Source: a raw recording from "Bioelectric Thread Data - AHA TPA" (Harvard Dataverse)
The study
The authors make fibrin threads seeded with human iPSC-derived cardiomyocytes (WTC-GCaMP6f line), meant to carry excitation between pieces of heart tissue. The collection includes optical mapping of threads alone, of one thread bridging two tissues, and of a sutured rat heart.

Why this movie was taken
It is one of repeated trials on a single preparation, two linear engineered heart tissues (upright bars) bridged by a thread (crossbar), day 2 of coupling. Here the mould was rotated and the tissue not paced in earlier trials is stimulated (inferred to be at left). Left panel: raw fluorescence, grey (voltage dye di-4-ANEPPS). Right panel: -dF/F, 0-5%, black-purple-orange-pale yellow; bright = depolarised. Eight pulses, first at 0.29 s, then every 1.000 s; a stimulus does not imply a response. 409 frames of 20 ms (averaged from 1 ms frames), 0-8.18 s, so faster events are blurred. Change is measured against a 2 s running baseline, lightly smoothed and damped in dim areas. Motion is uncorrected: edge flicker can be movement, and glow beside tissue scattered light. Use of a contraction blocker is not recorded. Scale unknown.

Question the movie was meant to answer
When the other tissue is paced at 1 Hz, which of the two tissues and the thread show voltage changes, when, and how do these relate to the stimuli?

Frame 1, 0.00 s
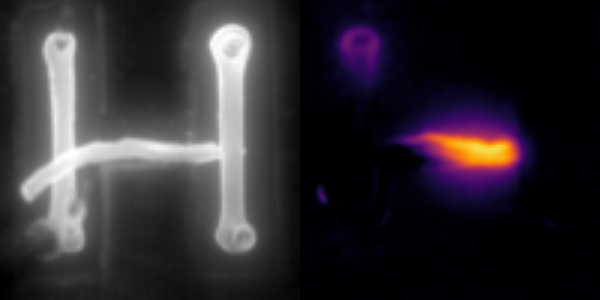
Two strips of engineered human heart tissue are bridged by a fibrin thread seeded with iPSC-derived cardiomyocytes. In such cells, Na⁺ and Ca²⁺ currents depolarise the membrane, and gap junctions pass current to neighbours, so excitation spreads wherever living, coupled cells form an unbroken path with enough current to bring the next cells to threshold. iPSC-derived cardiomyocytes are often immature and can also fire spontaneously. Pacing one tissue, probably the left, tests whether its beats cross two junctions: tissue to thread, then thread to the far tissue. After two days of contact, either could still be weak.

The thread is already depolarised before the first pulse, due at 0.29 s, so this activity was not triggered by any listed stimulus. Its di-4-ANEPPS signal is strongest toward the right tissue and stops abruptly at that junction, while the right tissue stays dark; the halo beside the thread is probably scattered light. The thread's stretch over the left tissue is also dark, and only that tissue's upper end glows weakly. The thread is probably firing on its own or finishing an earlier beat, and the left tissue's end may be repolarising or starting to fire. One frame cannot give direction, or show whether the right junction is blocked or simply out of phase.

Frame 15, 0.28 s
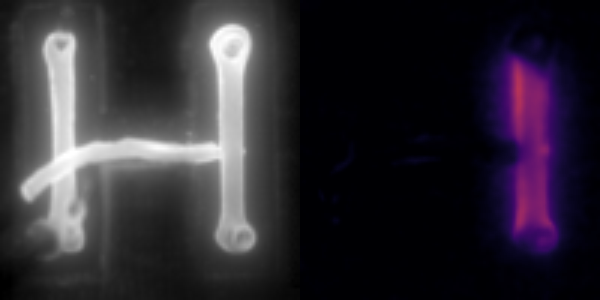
The thread's beat has crossed into the right tissue, so that junction is not blocked in this direction. The right tissue first depolarises where the thread meets it, at about 0.10 s, and the wave then runs both ways along the bar, reaching the lower end by 0.28 s while the upper end is still dark. Most of this spread precedes the 0.29 s pulse, so the pulse did not cause it.

The thread near the junction was already strongly depolarised at 0.00 s, so the tissue responded at least about 0.1 s later. That delay probably reflects source-sink mismatch: a narrow, weakly coupled thread must charge a much larger tissue.

The thread repolarises from its left part toward the junction, which fits left-to-right travel. The left tissue's upper end only fades, so it was repolarising, not starting to fire. The beat may have begun in the left tissue, but its start was not recorded.

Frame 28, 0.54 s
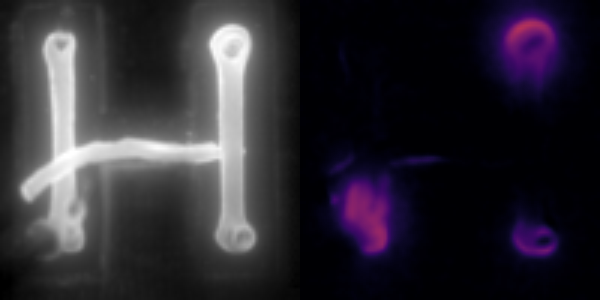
The left tissue now begins a new beat at its lower end, while the right tissue finishes the one it received through the thread. The left end is still dark at 0.40 s, depolarises patchily by 0.46 s and fills in by 0.54 s, reaching just short of the thread crossing. This could be the first paced response, but a lag of about 0.15 s after the 0.29 s pulse is long for direct capture. Slow conduction from an unseen capture site or a spontaneous beat is also possible; a fixed lag after later pulses would favour pacing. The thread has not answered: its faint, thin edge lines were already present and are probably motion.

In the right tissue, the wave reaches the upper end by about 0.40 s. Repolarisation starts near the junction and moves toward both ends, following the activation order. Near the junction, cells stay depolarised for roughly 0.3 s, as K⁺ currents eventually outweigh Ca²⁺ entry.

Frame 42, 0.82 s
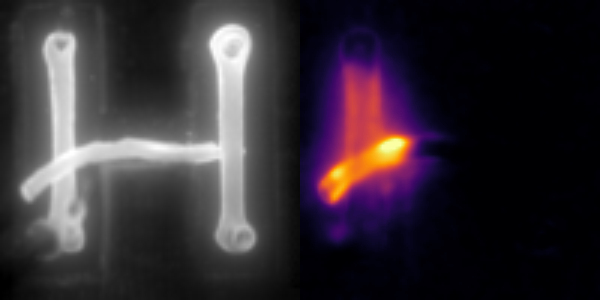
The left tissue's beat now passes the thread crossing and excites the thread, so the tissue-to-thread junction works. The wave pauses just below the crossing from about 0.54 to 0.58 s, and cells above it depolarise by 0.64 s. The thread follows, first along its upper edge over the tissue (0.68-0.72 s), then toward both its free left end and the right tissue. The upper edge probably fires first because current enters from cells already excited above the crossing. The pause suggests slow conduction there, although the thread hides the tissue beneath.

By 0.82 s the upward wave nears the tissue's upper end, while the lower end has largely repolarised. The thread's front has just left the tissue; its middle and right parts are still unexcited. The right tissue has recovered and is probably excitable again. This order supports a left-tissue origin for the first beat too. The thread's stronger signal need not mean a larger voltage, since -dF/F also depends on staining and background.

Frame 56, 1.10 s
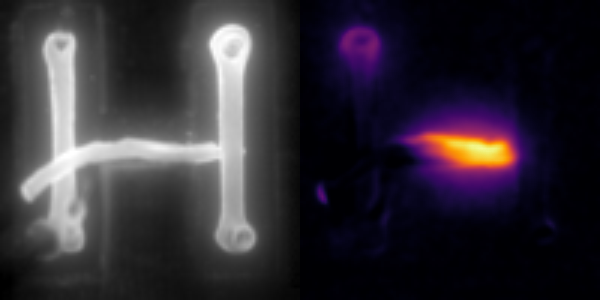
The thread now carries the left tissue's beat across the gap. Its depolarised front, which had just left that tissue at 0.82 s, advances without stopping and reaches the edge of the right tissue by 1.10 s, at a roughly steady pace after a slower start. Each stretch of cardiomyocytes is therefore bringing the next to threshold, so this is active propagation rather than passive decay. The right tissue has not yet fired.

Recovery follows in the same order. The left tissue's wave reaches its upper end by about 0.92 s, then repolarises upward from the crossing. The thread over that tissue recovers by about 0.96-1.00 s, its free end later. Across the gap, signal lingers along the thread's upper edge while the lower edge shows the opposite change, so the thread is probably shifting slightly as it contracts; longer action potentials along that edge need not be invoked.

This state closely repeats that at 0.00 s, strengthening the left-to-right reading of the first beat. The two beats are thus about 1.1 s apart. The first preceded every listed pulse, so either spontaneous beating near the pacing rate or pacing already running before the recording could explain it.

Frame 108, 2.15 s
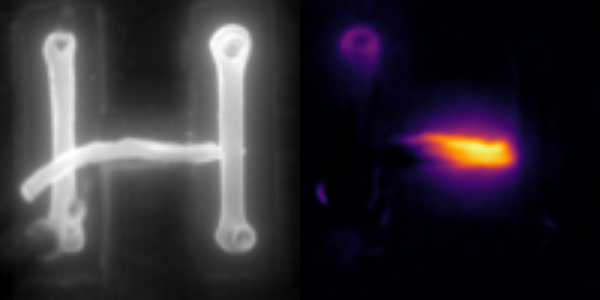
The thread delivers the second beat to the right tissue, and the left tissue then sends a third along the same route. By 1.28 s the right tissue has fired at the junction, and the wave runs toward both ends, leaving the upper end last. This beat began in the left tissue well before the 1.29 s pulse, so its arrival close to that pulse is travel time, not direct capture. The thread stays quiet behind it, so no re-excitation returns to the left.

The left tissue's lower end is essentially unexcited at 1.44 s and half depolarised at 1.51 s, about 0.22 s after the 1.29 s pulse; the previous beat lagged its pulse by about 0.19 s. A lag this similar suggests pacing with a slow or hidden start, but its slight growth means the cycle is about 1.03 s rather than exactly 1 s, so a spontaneous focus near 1 Hz is not excluded. By 1.80 s the tissue above the crossing and the thread are active, and by 2.15 s the thread's front is again at the right junction, with the right tissue unexcited. All three parts therefore recover in time to conduct one-to-one.

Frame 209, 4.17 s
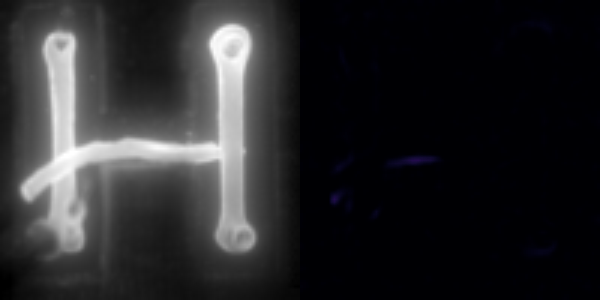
The left tissue has missed a beat, and the thread and right tissue fall silent with it. The preceding beat began at the left lower end at about 2.55 s and ran the usual route: its front reached the right junction by about 3.2 s, the right tissue began firing there by 3.35 s, and it had largely recovered by 4.03 s. On the earlier rhythm, the left tissue's lower end should have fired again near 3.6 s and the thread should be strongly depolarised now. Neither happens, so the failure lies upstream of the thread, not at its junctions; the faint edge lines are probably motion. Neither thread nor right tissue fires on its own during this pause.

The 3.29 s pulse has produced no visible response, not even a local one in the lower left tissue. Before it, the lag from pulse to left lower end grew from 0.19 to 0.22 to 0.26 s. A lengthening lag followed by a dropped beat suggests Wenckebach-like failure of capture at or near the pacing site: each late response leaves the cells there less time to recover before the next pulse. A slower spontaneous focus that paused remains possible from this trial alone.

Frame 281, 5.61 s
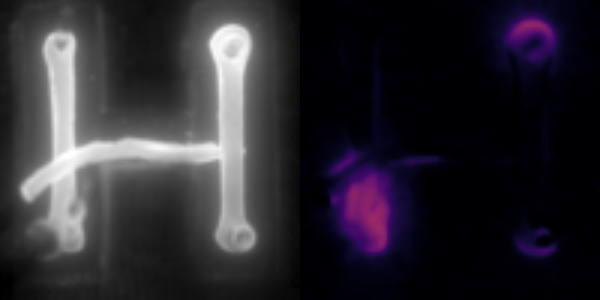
The left tissue has resumed beating after the dropped beat, and the thread again carries excitation to the right tissue, so the failure was temporary. The left tissue's lower end depolarises at about 4.41 s, only 0.12 s after the 4.29 s pulse, against 0.26 s for the beat before the pause. The tissue above the crossing and the thread over it follow by about 4.61 s, the thread's right end by about 4.97 s and the right tissue by about 5.2 s; both its ends are now finishing repolarisation.

A short lag after a drop is what Wenckebach-like block predicts, since rest lets cells near the pacing site regain excitability. Coincidence is unlikely: in another trial on this preparation, beats drop twice at 1 Hz and resume 0.13-0.14 s after a pulse each time. Conduction is also slightly quicker after the rest, taking 0.56 s from the lower left tissue to the thread's right end, against about 0.61 s before.

The left tissue's next beat starts about 0.20 s after the 5.29 s pulse, so the lag is growing again, and has filled its lower end just short of the crossing. Faint signal along the thread's edge could be motion or early firing.

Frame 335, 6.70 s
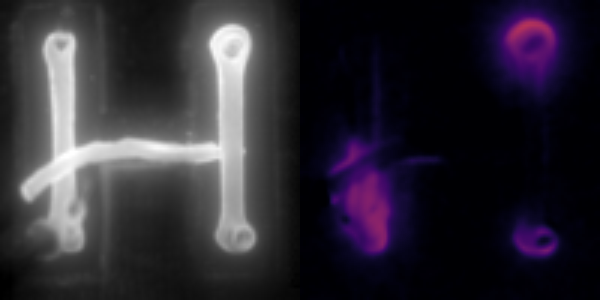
The preparation has conducted another beat one-to-one, and the left tissue has already begun the next. The earlier beat excited the left tissue above the crossing and the thread there by 5.79 s, reached the right junction by 6.16 s and spread both ways through the right tissue by 6.34 s. Its ends are now repolarising.

The lag is lengthening again. The left lower end was half depolarised about 0.20 s after the 5.29 s pulse and is so about 0.24 s after the 6.29 s pulse, against 0.12 s for the first beat after the pause. This repeats the trend before the dropped beat, as Wenckebach-like capture would predict. A spontaneous rhythm slightly slower than 1 Hz would drift similarly, but would not explain why the sequence restarted so soon after a pulse.

Cells just above the crossing, at the tissue's outer margin, now depolarise while most of the thread over them remains dark. This supports the earlier idea that excited tissue above the crossing drives the thread.

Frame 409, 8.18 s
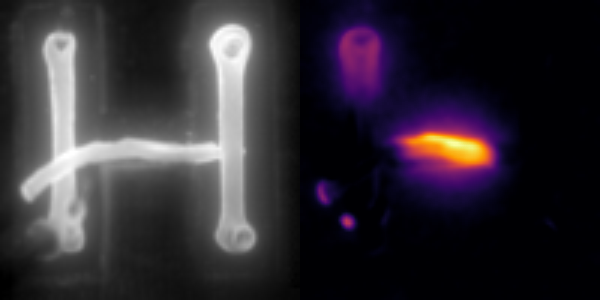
The left tissue has driven another complete beat through the thread into the right tissue, and the next beat is again crossing the gap, so both junctions still conduct one-to-one. The thread's front reached the right junction by about 7.22 s, the right tissue fired there by 7.36 s, and the wave spread both ways to its ends by 7.62 s. The left lower end was already firing patchily by then, and the thread over that tissue was active by 7.90 s.

The lag is still growing: the left lower end is dark 0.21 s after the 7.29 s pulse and half depolarised only at about 0.32 s, the longest lag of the recording. Travel from left tissue to thread takes about as long as before, so the extra time arises upstream, at or before the visible origin. Cycles of about 1.04-1.08 s alone would also fit a drifting focus, but the growing lag, drop and short-lag restart together favour Wenckebach-like capture; the recording ends before another drop. The small spot that appears beside the left lower end at about 7.0 s persists between beats, so it is probably debris or a bubble and not a pacing focus.

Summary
In this preparation, iPSC-derived cardiomyocytes in the left tissue excite cardiomyocytes in the thread, which then excite the right tissue. Each beat seen to start does so in the left tissue's lower end, slows at the crossing and depolarises the tissue above it. It then enters the thread and takes roughly 0.4 s to reach the right tissue, which fires first at the junction and then toward both ends. Repolarisation follows the same order.

The first beat was already in the thread at 0.00 s, before any listed pulse. Later beats started at the left lower end at about 0.48, 1.51, 2.55, 4.41, 5.49, 6.53 and 7.61 s and crossed mid-thread at about 0.91, 1.95, 3.00, 4.82, 5.93, 6.98 and 8.06 s. The right tissue fired near the junction at about 0.1, 1.2, 2.3, 3.3, 5.1, 6.2 and 7.3 s; the last beat was still crossing at the end. One beat was missing in all three parts after the 3.29 s pulse. Neither thread nor right tissue was seen to start a beat.

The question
Both tissues and the thread depolarise, in the order left tissue, thread, right tissue, and both junctions conduct in this direction. No return excitation was seen.

Seven of the eight pulses were followed by a beat, at lags to the left lower end of 0.19, 0.22 and 0.26 s, then none after 3.29 s, then 0.12, 0.20, 0.24 and 0.32 s. The pause of 1.86 s is shorter than two preceding cycles. This is Wenckebach-like capture in or next to the paced tissue, not failure of the thread. Other trials on the same preparation support this: one drops beats at 1 Hz twice, each time restarting with a lag of 0.13-0.14 s, and two follow all eight pulses at a nearly fixed 0.11-0.13 s. In an earlier unpaced recording, eight beats seen from their start arise irregularly in the opposite tissue (allowing for the rotation), so the left origin here also points to pacing. The first beat was probably evoked by pacing already running, since the two fully captured trials show a beat in step with the pulses before the first listed one. A spontaneous contribution in this trial is not strictly excluded.

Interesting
1. The lag lengthens, a beat drops, and the lag shortens. The left tissue is not inherently too slow for 1 Hz, because later trials captured every pulse at 1 Hz and, near the pacing site, at 1.5 Hz. The pulse was therefore probably close to threshold, which falls as cells recover (modelled in PMC5319764), so late responses leave too little recovery for the next pulse. A similar build-up of delay before block occurs at the rabbit atrium-AV node boundary (PMC10154624). I am fairly confident of the pattern but not of the cause, as stimulus strength and contact are not recorded. Stepping pulse strength at a fixed rate would test this.

2. The wave loses about 0.1 s at the crossing, and the thread fires just after tissue above it. The thread may load the tissue, or be coupled mainly along one edge. This entry may be the weaker link: at 1.5 Hz, tissue above the crossing fired twice without the thread following. I am confident in the order but not the cause, since the thread hides tissue beneath. Unaveraged 1 ms maps before and after cutting the thread, plus connexin-43 staining, would test this.

3. The right junction appears to delay excitation by about 0.1 s without a failure in this trial. This fits source-sink mismatch, as where thin Purkinje fibres meet ventricular muscle (PMC10154624); my confidence is moderate, as 20 ms averaging and scattered light blur arrival. Varying thread width, partly blocking gap junctions and pacing the right tissue would test safety and direction dependence.

